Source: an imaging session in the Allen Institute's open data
# At the top of visual cortex, each kind of stimulus drives largely different cells

A mouse watched five kinds of display in one hour: flashed spots, a small patch of moving stripes, the same stripes filling the screen, flashed photographs and a film. In the shallowest excitatory neurons of its primary visual cortex, each change of display replaced most of the strongly active population. The cells that answered the spots largely ignored the stripes. The cells that answered the photographs fell nearly silent during the film. Even enlarging the stripes passed the activity to different cells.

The mouse happened to put this arrangement to a test. It sat almost motionless for 35 minutes and then ran for most of the next 18. During running, responses grew and a recurrent surging in the surrounding tissue stopped, but the cells kept their allegiances.

## The circuit and the experiment

These neurons lie 50 to 130 µm below the brain surface, where the nearly cell-free layer 1 gives way to layer 2. Only one of them sat at 50 µm, against 166 at 130 µm. Pyramidal cells here are known to combine visual input relayed from below with lateral input from their neighbours and feedback from higher areas. They are also hard to drive. In anaesthetised mice, about half of superficial cells responded to moving stripes, or gratings, compared with about 90% in layer 4 (O'Herron and colleagues, 2020).

The animal was a 140-day-old male from the Allen Institute's V1 Deep Dive project, head-fixed, free to run and given no task. Its excitatory neurons made the calcium indicator GCaMP6s, and six planes were imaged six times a second. They revealed 471 cells, counting those seen in several planes once. The glow of the surrounding axons and dendrites, called neuropil, is treated separately from the cell bodies. A cell is "active" when its signal stands about five times above its noise. That probably requires a burst of spikes, so a silent cell may still fire occasionally.

Each kind of stimulus appeared once in each half of the hour, and the first half also held five minutes of plain grey. Gratings drifted in 12 directions for two seconds at a time. Spots and photographs changed about three times a second, with 12 photographs in the first half and 118 in the second. The film was a repeating two-minute clip. All measurements below come from this one session.

## Five intermingled groups divide the stimuli

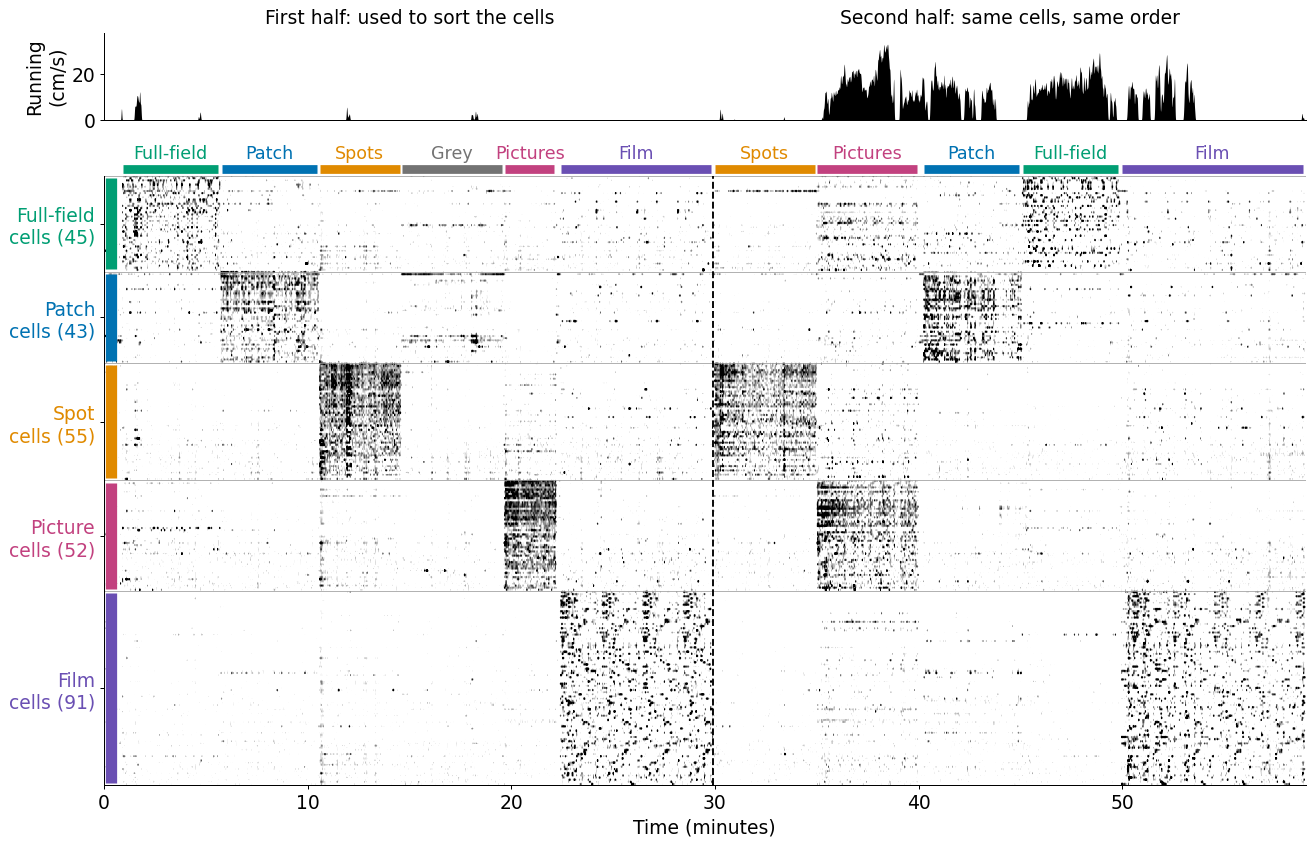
Each row of the figure is a cell, and dark marks show its activity. In the first half hour, 286 cells were active for more than 5% of at least one kind of stimulus. They are sorted by their favourite kind, so the second half is an independent test. There, 252 of them (88%) had the same favourite, where chance would give 22%. The median cell gave 90% of its active time to that favourite. Full-field cells were the least loyal, at 67%, and most that strayed went to the photographs.

Across cells, activity in two blocks of the same kind correlated at 0.61 to 0.93. Between different kinds, the correlation lay between −0.15 and 0.12. Slow drift cannot explain this, because the groups returned after many minutes and in a different order. Nor is it a product of dim cells barely crossing a threshold: among cells from the brightest third, 83% kept their favourite.

Over the whole hour, 329 cells (70%) belonged to a group: 54 spot cells, 51 patch cells, 41 full-field cells, 87 picture cells and 96 film cells. The groups were thoroughly mixed. Near neighbours shared a group 21% of the time, against 22% by chance, and every group had a mean depth between 107 and 111 µm.

Two results argue against calling them five cell types. First, 60% of the grouped cells responded reliably to some other kind of stimulus, although usually very weakly. Second, the groups need not exclude one another. Only 59 cells passed the 5% mark for two or more kinds, against 94 expected by chance, but imaging finds cells by their activity. About 350 unseen silent cells would remove that shortfall.

The likeliest mechanism is a high firing threshold, enforced by inhibition, that exposes only the peak of each cell's broader input. Electrical recordings, which detect single spikes, have found a continuum of preferences in mouse visual cortex (Dyballa and colleagues, 2024). The groups seen here may be the separate peaks of such a continuum.

## A larger grating recruits different cells

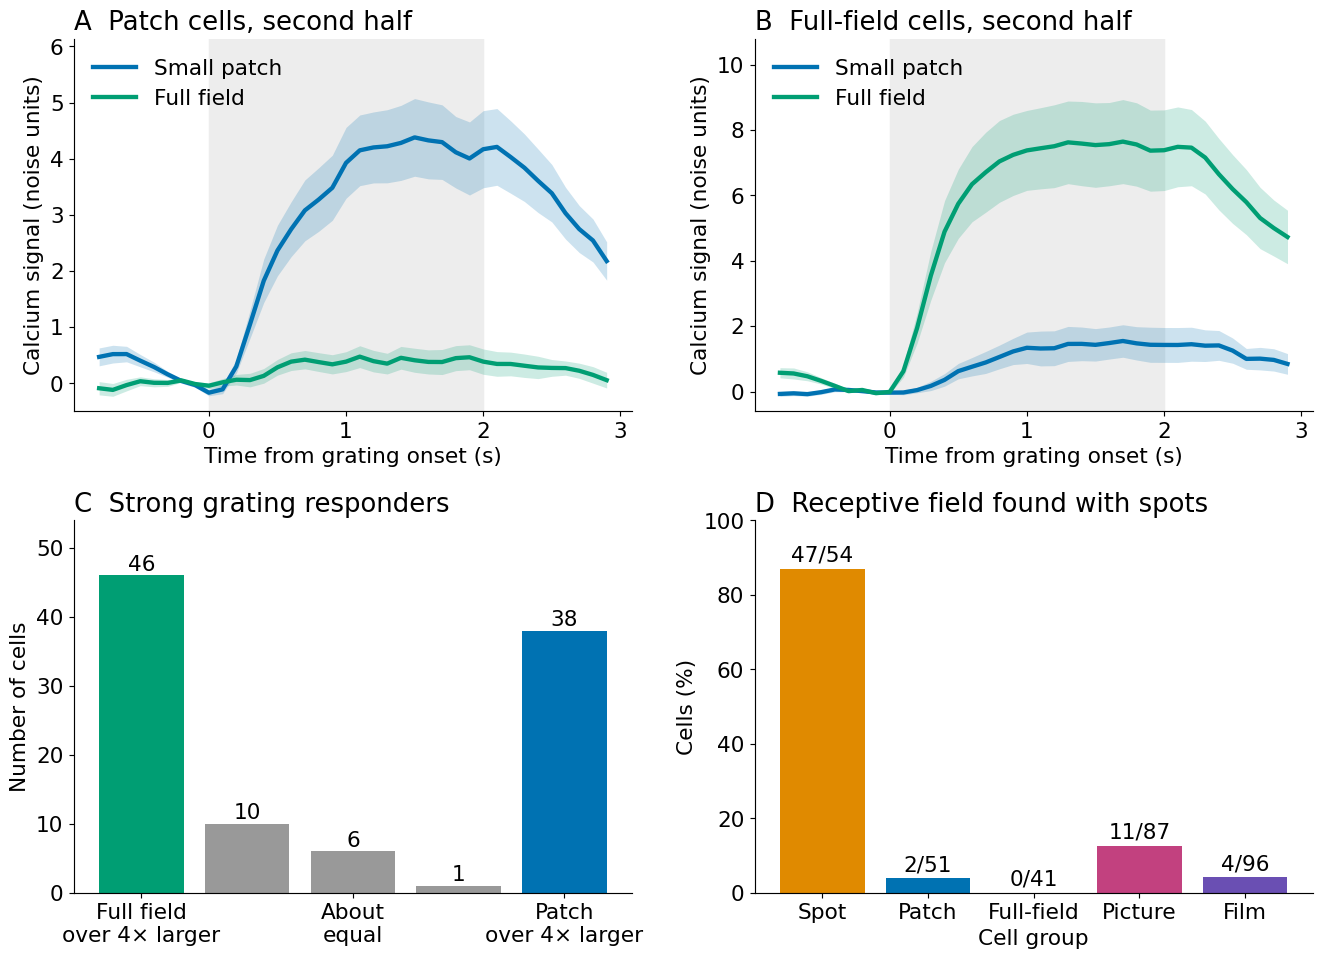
A full-field grating contains the small patch, so it might be expected to drive the patch's cells and more besides. It did not. When its best grating later filled the screen, a typical patch cell from the first half gave only 8% of its patch response (panel A). Full-field cells did the reverse, giving the patch 17% of their full-field response (panel B).

Few cells lay between these extremes. Of 101 strong grating responders, 46 favoured the full field more than fourfold and 38 favoured the patch more than fourfold. Only six responded about equally (panel C). The neuropil brightened similarly for both sizes, so both stimuli reached this piece of cortex.

Counting weak responders too, 35% of all cells were tuned to full-field gratings and 26% to patches. The 65 cells tuned to both kept their preferred orientation across sizes, within a median of 12°. Size therefore governed how strongly a cell fired while leaving its preferred angle largely alone. Full-field cells were much the sharper group, scoring 0.72 against 0.39 for patch cells on a scale from no orientation preference (0) to a single orientation (1).

The patch cells probably show strong surround suppression, in which stimulation around a cell's receptive field, the part of the scene that drives it, cancels its response. A circuit for this is known. Somatostatin interneurons pool the output of layer 2/3 pyramidal cells over a wide area and inhibit them as a stimulus grows (Adesnik and colleagues, 2012). Some patch cells may instead respond to the patch's edge, which the full field lacks.

The full-field cells are harder to explain. They may need lateral support from similarly tuned cells along an extended contour, which would also sharpen their tuning. A duller possibility is that their receptive fields lay just outside the patch. Size preference did not vary with position in the tissue, but neighbouring cells' fields scatter and only one patch position was tried, so this remains open.

## The cells that spots can map respond little to gratings

Flashed spots are the standard way to find a receptive field. Here they revealed one in 74 cells (16%). These included 47 of the 54 spot cells, but only 2 of the 51 patch cells and none of the 41 full-field cells (panel D). The spot cells' fields clustered near the middle of the screen, and 25 of the 47 were driven best by dark spots and 22 by light ones.

The neglect was largely mutual. Only 4 of the 74 mapped cells were active for more than 5% of either grating stimulus, compared with 22% of all cells, although about a third of the 74 showed faint grating tuning. Even spot cells whose fields lay at the estimated position of the patch stayed below the 5% mark when it was shown.

Spot cells may need a small, abrupt change against an empty background, with even a modest patch recruiting enough inhibition to stop them. That is a guess. The measured consequence is that, at this depth, receptive field maps and strong grating responses come from largely different neurons.

## Photographs and film drive separate populations

Both stimuli show natural scenes, so their separation is perhaps the most surprising. The 52 cells picked out by the first 12 photographs later responded to 106 other photographs at 66% of their response to the original set. To the film they gave 2%. Film cells gave the photographs 16% of their film response.

Both groups cared about content. A typical picture cell responded at more than half its peak to only about five of the 118 photographs. Film cells fired at particular moments of the clip, and their time courses in the two halves of the hour had a median correlation of 0.74. Different fifths of the clip recruited partly different cells, so film cells were a loose collection.

Since picture cells carried their preference over to new photographs, the manner of presentation probably matters as well. Photographs replace the whole scene at once, whereas a film changes smoothly. Picture cells may depend on brief, fast-adapting input and film cells on sustained motion. Flashing alone was not enough, because spots flashed at the same rate left picture cells nearly silent. The evidence from the film is weak: picture cells did respond when the clip jumped back to its start, but mostly on one of eight occasions. The two stimuli may also have differed in contrast and detail.

## On a grey screen, a few patch cells supply much of the activity

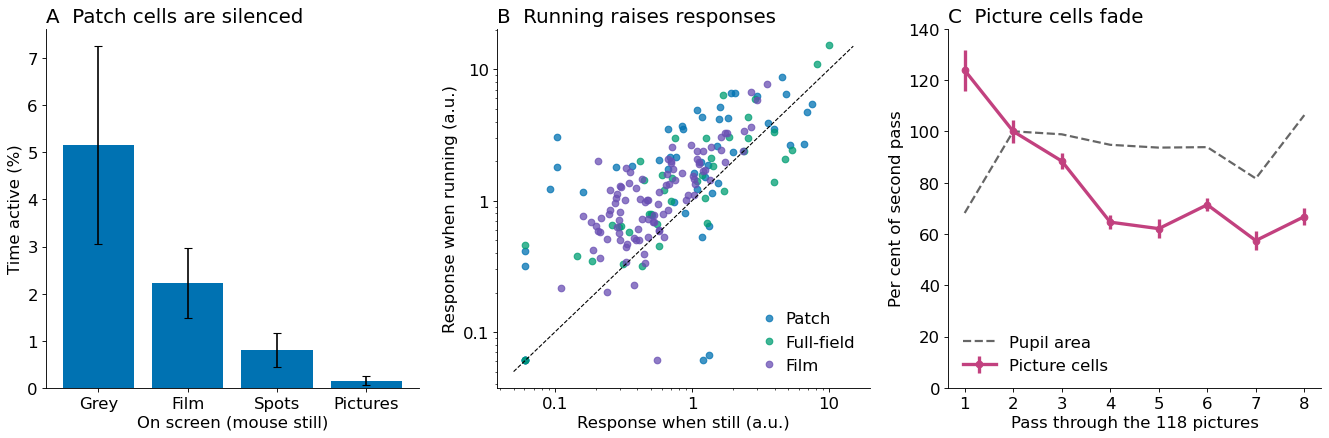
This layer was very quiet. At an average moment, 2 to 7% of cells were active during stimuli and 1.1% on the grey screen. Two thirds of the cells produced no detectable event in five minutes of grey. Over the hour, the median cell had 0.7 events a minute. Events typically lasted three seconds, including the indicator's slow decay, and the largest tenth carried a third of a cell's event signal.

The little activity on grey was concentrated. Patch cells made up 11% of the population but 12 of the 19 cells that were active for more than 5% of that period. With the mouse still, they were active 5.2% of the time on average, ten times as much as other cells. Five cells supplied about three quarters of this, and the median patch cell was active less than 1% of the time.

Flashed stimuli shut this activity down (panel A). The group's active time fell to 0.8% during spots and 0.2% during photographs, when 31 cells became less active and only a few more active. The fall during the film was not reliable. One exceptional cell was active for 90% of the grey period and 2 to 3% of the photographs. Without it, the group still fell from 3.4% to 0.1%.

A plausible reading is that some patch cells rest close to threshold and are held down by inhibition recruited from across the scene. That would account for both their resting activity and their dislike of large gratings. Against this, only four cells in the whole volume were measurably suppressed by individual full-field gratings, hardly more than chance, although inhibition of an already silent cell is invisible to calcium imaging.

## Responses grow with running but fade within minutes

When the mouse ran, at a median of 14 cm/s, its pupil area tripled. Responses grew 1.3-fold in full-field cells, 1.6-fold in patch cells and 1.9-fold in film cells viewing the same frames (panel B). They rose in 32 of 41, 37 of 51 and 90 of 96 cells respectively. Most running came late in the hour, so these factors are approximate: the film's was about 1.5 against early still viewings and over 2 against late ones. The grating effects did survive allowance for elapsed time and eye position.

Stronger visual responses during running are well known (Niell and Stryker, 2010). They are often attributed to VIP interneurons, which become active during running and inhibit somatostatin cells. That might be expected to free patch cells from their surround, yet their meagre 8% response to full-field gratings came from a block in which the mouse ran 89% of the time. This fits evidence that running actually increases somatostatin cells' responses to large stimuli (Dipoppa and colleagues, 2018).

Arousal also failed to prevent fading. Between the second and eighth passes through the 118 photographs, less than four minutes apart, picture cells lost a third of their response, and 66 of the 87 declined (panel C). The mouse ran for over 90% of both passes, and its pupil was slightly larger in the later one.

Repetition need not be the whole cause. Grating cells lost about a fifth of their response within blocks spent running, yet held steady when the mouse was still, so the boost from running may partly wear off. Picture cells probably also adapt, perhaps through synaptic depression. In the still mouse they lost about 30% during the first minute of the 12 photographs, then levelled off.

## Grating cells fluctuate with similarly tuned partners

Responses to an identical grating vary from trial to trial. Among pairs of patch cells, these fluctuations correlated at 0.16, compared with 0.02 between patch cells and other groups. Running, pupil size, eye position and elapsed time accounted for part of this, leaving 0.12. Discounting the shared neuropil signal as well left 0.07.

Tuning mattered in both grating groups. Full-field pairs correlated at 0.13 when their preferred orientations were similar and 0.01 when they were very different. For patch cells the values were 0.22 and 0.12. Similarly tuned cells therefore probably share input, and patch cells also rise and fall as a group. That common swing largely followed behaviour and time: allowing for them left only 0.05 between differently tuned patch cells. Eye movements could contribute, since they shift a small patch across receptive fields.

There was little sign of self-igniting assemblies. On the grey screen, apart from the signal common to the whole tissue, correlations were only about 0.03 among spot cells and among patch cells. Among film cells they were essentially zero. Most of what held a group together was its stimulus.

## In quiet rest the neuropil surges while few cell bodies join in

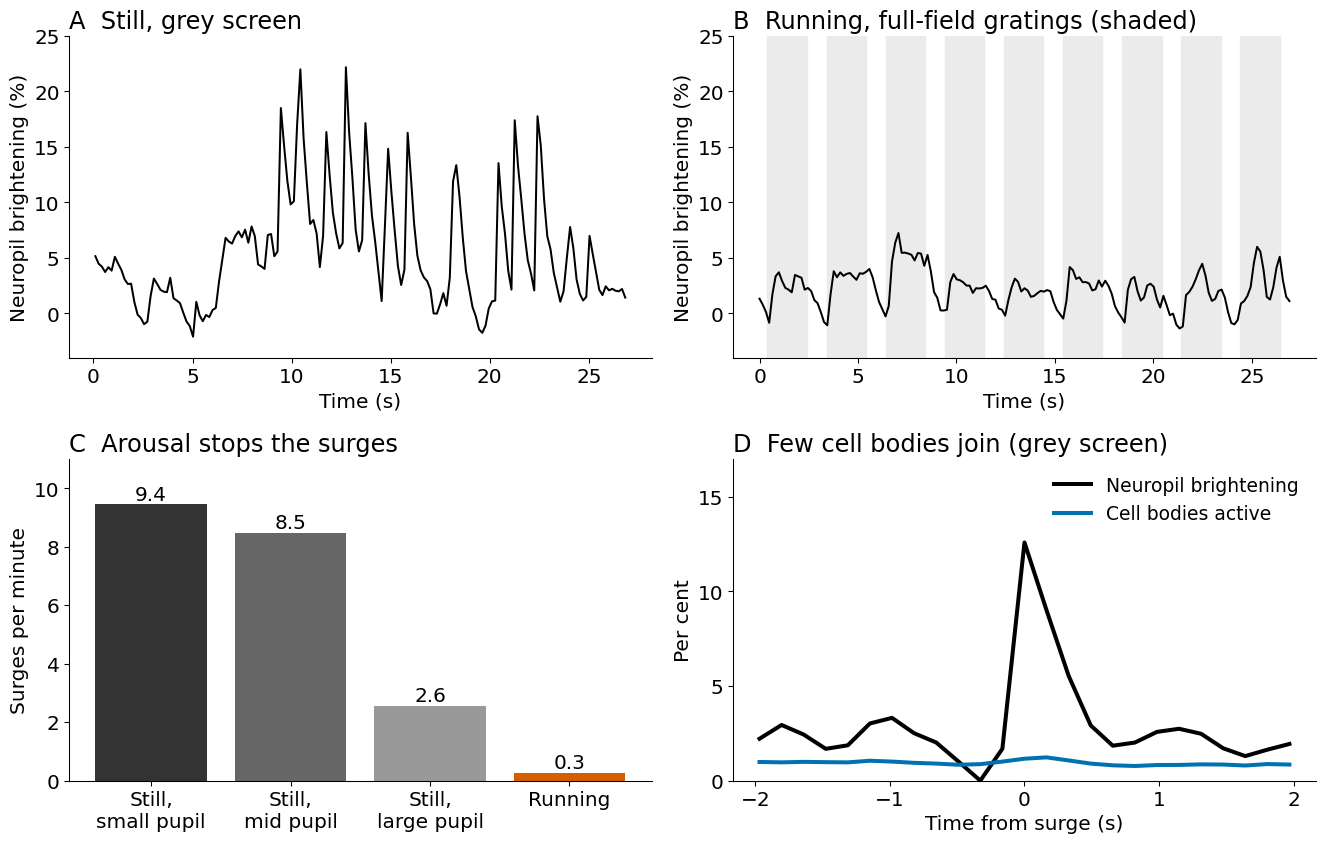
While the mouse sat still, the neuropil across the whole field repeatedly brightened by 10% or more within a third of a second, then faded in about half a second. A typical surge was about four times the neuropil's average response to a grating. Surges often came in trains about a second apart, even on a grey screen (panel A).

There were 280 surges in 41 minutes of stillness and four in 15 minutes of running (panel B shows a running stretch). The contrast held for the same kinds of stimulus, and surges returned when the mouse settled at the end of the hour. Within stillness, their rate fell from 9.4 a minute when the pupil was relatively small to 2.6 when it was large (panel C). Their near absence during running makes brain movement an unlikely cause.

Cell bodies barely joined in. On the grey screen, the share of active cells rose only from about 1.0% to 1.2% during a surge (panel D). Single spikes, or a small rise shared by all cells, could not be told from the neuropil's glow, but there was no mass bursting.

The surges probably reflect the synchronised cortical state of low arousal, perhaps carried by axons and dendrites from cells elsewhere, including deeper layers. Pupil dilation and running are known to accompany activity in the noradrenaline and acetylcholine fibres that regulate cortical state (Reimer and colleagues, 2016). One rival remains open. Some related indicator mouse lines have epileptiform discharges that can appear mainly in neuropil, although these are typically absent from visual cortex (Steinmetz and colleagues, 2017). No electrical recording was available to decide the matter.

## What this layer passes on

In this mouse, the top of layer 2 behaved as a strict filter. The tissue around the cells responded to gratings of either size and surged by itself during rest, yet only a few per cent of cell bodies were strongly active at once. The kind of stimulus largely decided which cells those were, while their strength varied with arousal and time. A downstream area could learn much about the size and timing of a stimulus simply from which cells were active. Whether the same cells keep these roles across days, or deeper layers behave alike, is beyond what one hour in one animal can show.

